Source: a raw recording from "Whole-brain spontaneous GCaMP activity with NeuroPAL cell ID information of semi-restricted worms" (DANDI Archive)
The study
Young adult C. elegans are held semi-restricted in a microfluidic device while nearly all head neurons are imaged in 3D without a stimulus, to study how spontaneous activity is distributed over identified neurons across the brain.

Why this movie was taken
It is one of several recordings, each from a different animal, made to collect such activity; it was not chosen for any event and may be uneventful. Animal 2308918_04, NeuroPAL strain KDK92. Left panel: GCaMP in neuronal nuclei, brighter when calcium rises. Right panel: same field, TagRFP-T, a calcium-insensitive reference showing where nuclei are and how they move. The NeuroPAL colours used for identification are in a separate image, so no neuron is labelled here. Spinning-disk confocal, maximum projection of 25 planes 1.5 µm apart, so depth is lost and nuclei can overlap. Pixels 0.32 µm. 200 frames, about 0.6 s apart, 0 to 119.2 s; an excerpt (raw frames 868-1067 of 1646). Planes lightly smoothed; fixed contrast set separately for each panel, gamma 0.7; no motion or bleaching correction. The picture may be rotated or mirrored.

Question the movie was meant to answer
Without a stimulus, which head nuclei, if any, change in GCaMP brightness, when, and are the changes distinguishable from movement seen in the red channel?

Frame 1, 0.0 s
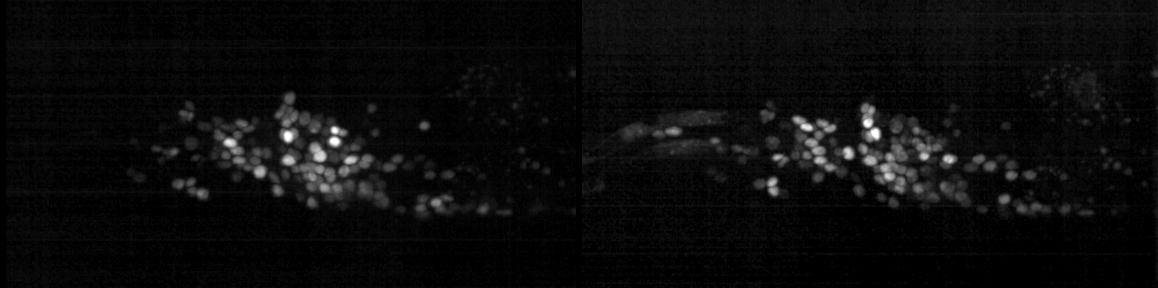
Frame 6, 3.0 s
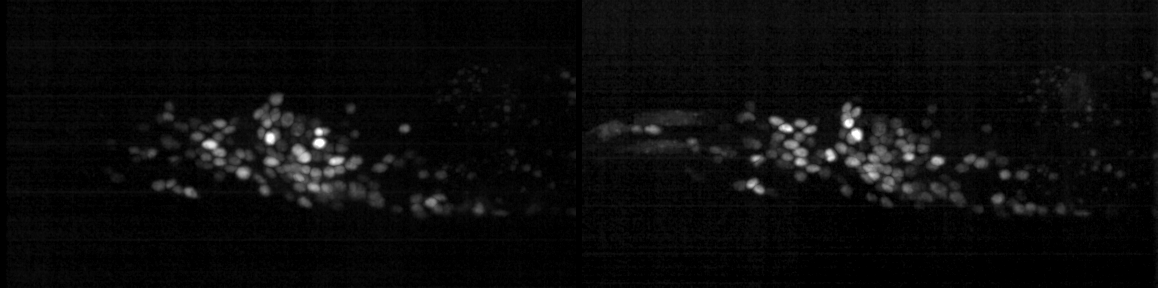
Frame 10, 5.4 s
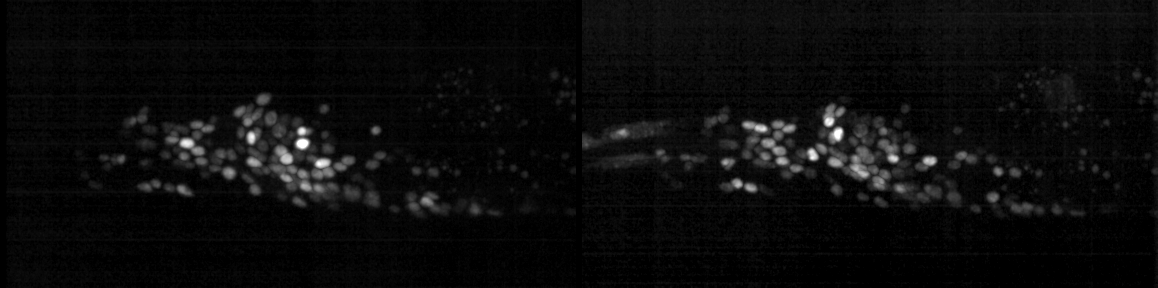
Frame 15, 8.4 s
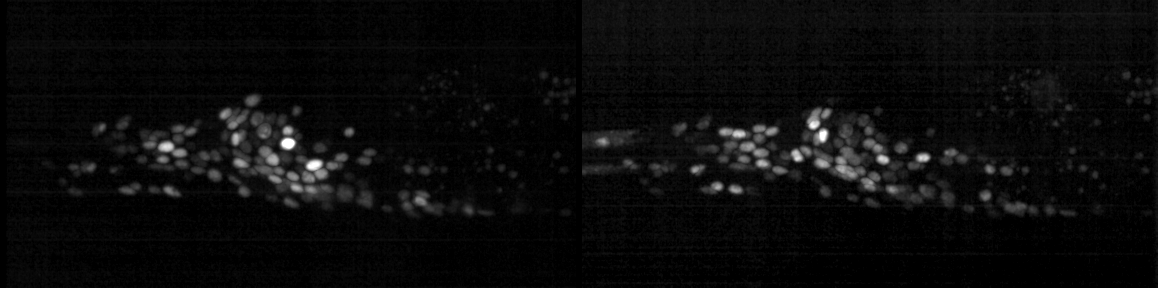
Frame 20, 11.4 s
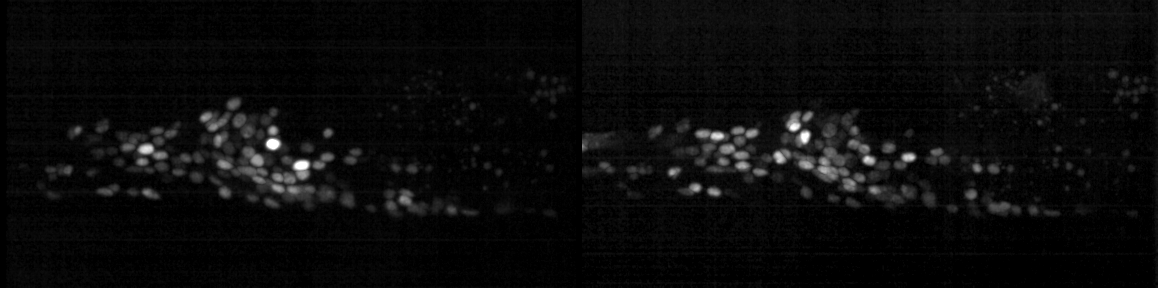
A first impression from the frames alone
Both long net head advances occur while the early-bright neuron set is active. By the notes, the two longest advances are the slide at 0-13 s and the roughly 17 µm advance at 46-52 s. The early-bright set is high at the start and again at about 45-51 s. While the front-edge group dominates, from about 56 s on, the head makes shorter back-and-forth strokes. The notes treat activity as largely separable from single strokes, and a link to net displacement per episode could still exist. The second calcium rise begins around 43-45 s, before the advance, so it does not simply follow it. Inference: this set may mark a state that biases net direction. Only two episodes are available, and much of the set already falls from about 4-14 s while the first slide continues.

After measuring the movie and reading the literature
Few head neurons bright during two longest slides
In one gently held worm two head neurons are bright during its two longest forward head slides and none of seven shorter ones, but two events cannot show whether they favour going forward, follow a preceding backward pull, or merely coincide.

The first reader saw a small group of nuclei bright during the two longest forward slides of the head and suggested a state that biases net direction. The overlap is real: two neurons, gap and dorsal, are active in the 2 longest of 9 advances and quiet in the other 7. What it means cannot be told from this clip.

I tracked the red nuclei and warped every frame to a common shape. The head advances 31.7 µm at 0-16 s and 16.9 µm at 46-52 s; no advance starting after 56 s exceeds about 12 µm. The second follows an 18.7 µm retraction and returns the head to where it began, so it is a rebound. The trunk moves about half as far, so part of each stroke is head and neck lengthening.

The GCaMP/TagRFP-T ratio rises four- to fivefold. Gap red also doubles, but GCaMP alone gives the same counts. The neighbour does not belong to the set: it stays bright long after the others fade and restarts at about 44-45 s.

I first read this as reversal activity: most of the one visible rise falls in the long retraction, the peak comes 3.6 s after the head turns, and decay follows, as reported for AVA (PMC8439659). Activity follows retracted position about 3 s later (r=0.64). A direct test weakened that reading. Only 1 of 10 retractions shows a rise; a 13-14 µm one shows none. The rise is first detectable at 36.5-37.1 s, in a small advance before the retraction. A leaky integrator of forward motion fits better than one of backward motion at 3 and 6 s and slightly worse at 10 s. Correlation with advance velocity is 0.39 (0 of 171 shifts as large).

The forward-bias reading has its own difficulties: most of the rise is in a retraction and activity falls during both long advances. With two episodes, one without an onset, chance is a serious rival.

In four other animals some cluster linked to long advances beat circular shifts in two and not in two; in one positive movie it was silent during the longest advance. Clusters were not matched cells.

Could the processing make it? The maximum projection can overlap nuclei, likely part of the gap trace, but dorsal red changes only 1.4x. The excerpt matters more: 200 of 1646 raw frames begin with the set already bright, leaving one onset. Cell identity, the motor meaning of head retraction, and any cause are untested. The dataset's paper is unpublished and its record does not mention this.

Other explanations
1) Chance overlap of two slow processes, about 0.25. For: two events, post hoc; no such cluster in 2 of 4 other animals. Against: circular shifts, weak with two events.
2) Turn or post-reversal activity, about 0.2. For: the peak comes after the turnaround and the neighbour starts at about 44-45 s. Against: gap and dorsal are up before the turnaround. No head-bend or identity test.
3) A state favouring forward net displacement (first reader), about 0.15. For: active in 2 of 2 longest advances and 0 of 7 shorter; velocity r=0.39; forward leaky model r=0.42 (p<0.01) after 20 s; first detectable rise in a small advance. Against: most of the rise is in a retraction; activity falls in both long advances; the second advance is a rebound; in one other animal the advance-linked cluster is silent in the longest advance.
4) Motion, depth or overlap artefact, about 0.05. For: gap red rises 2.1x. Against: dorsal red only 1.4x with G 6.4x; GCaMP-only counts agree.

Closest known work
Nearest: PMC8439659 (opened, passages): AVA calcium starts with backward movement, peaks around the reversal-to-forward switch and decays slowly. Same peak and decay as gap+dorsal in one episode; differs in identified cells, free movement, and a rise that here is detectable just before the retraction.
PMC12637446 (opened, passages): head-fixed worms in a device; AVA, AVE and RIM correlate negatively with forward body-wave frequency; the head is still, the tail is imaged.
PMC7014571 (opened, passages): anticorrelated forward and reverse neurons persist in immobilised worms.
PMC8570696 (opened, passages): AIB, AVA and RIM in reversals; AIB, RIB and RIV in turns.
PMC13246447 (opened, passages): ordered neural sequences across reversals, turns and runs.
PMC13661047 (opened, passages): AVA and RME clusters in restrained worms.
Left as new: only two unidentified nuclei in one worm that are active in its two largest head strokes and not in smaller ones.

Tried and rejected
A firm reversal reading (my first draft, 0.6): lowered after a check, where 1 of 10 retractions has a rise and the forward leaky model fits better at short time constants. Neighbour as part of the set: best-lag r with position 0.14, p=0.585. Retraction-window clusters in the main clip: p=1.00. Brain-wide link: 1 of 32 dynamic nuclei in the main clip has r>0.5 with head position, 0-4 in other movies. Post nucleus (302,163) excluded: red changes with green and with strokes. rec_16020021 tracking rejected for jumps of about 100 µm; trunk templates in rec_16020015 and rec_16020019 jumped as well, head and ring used.

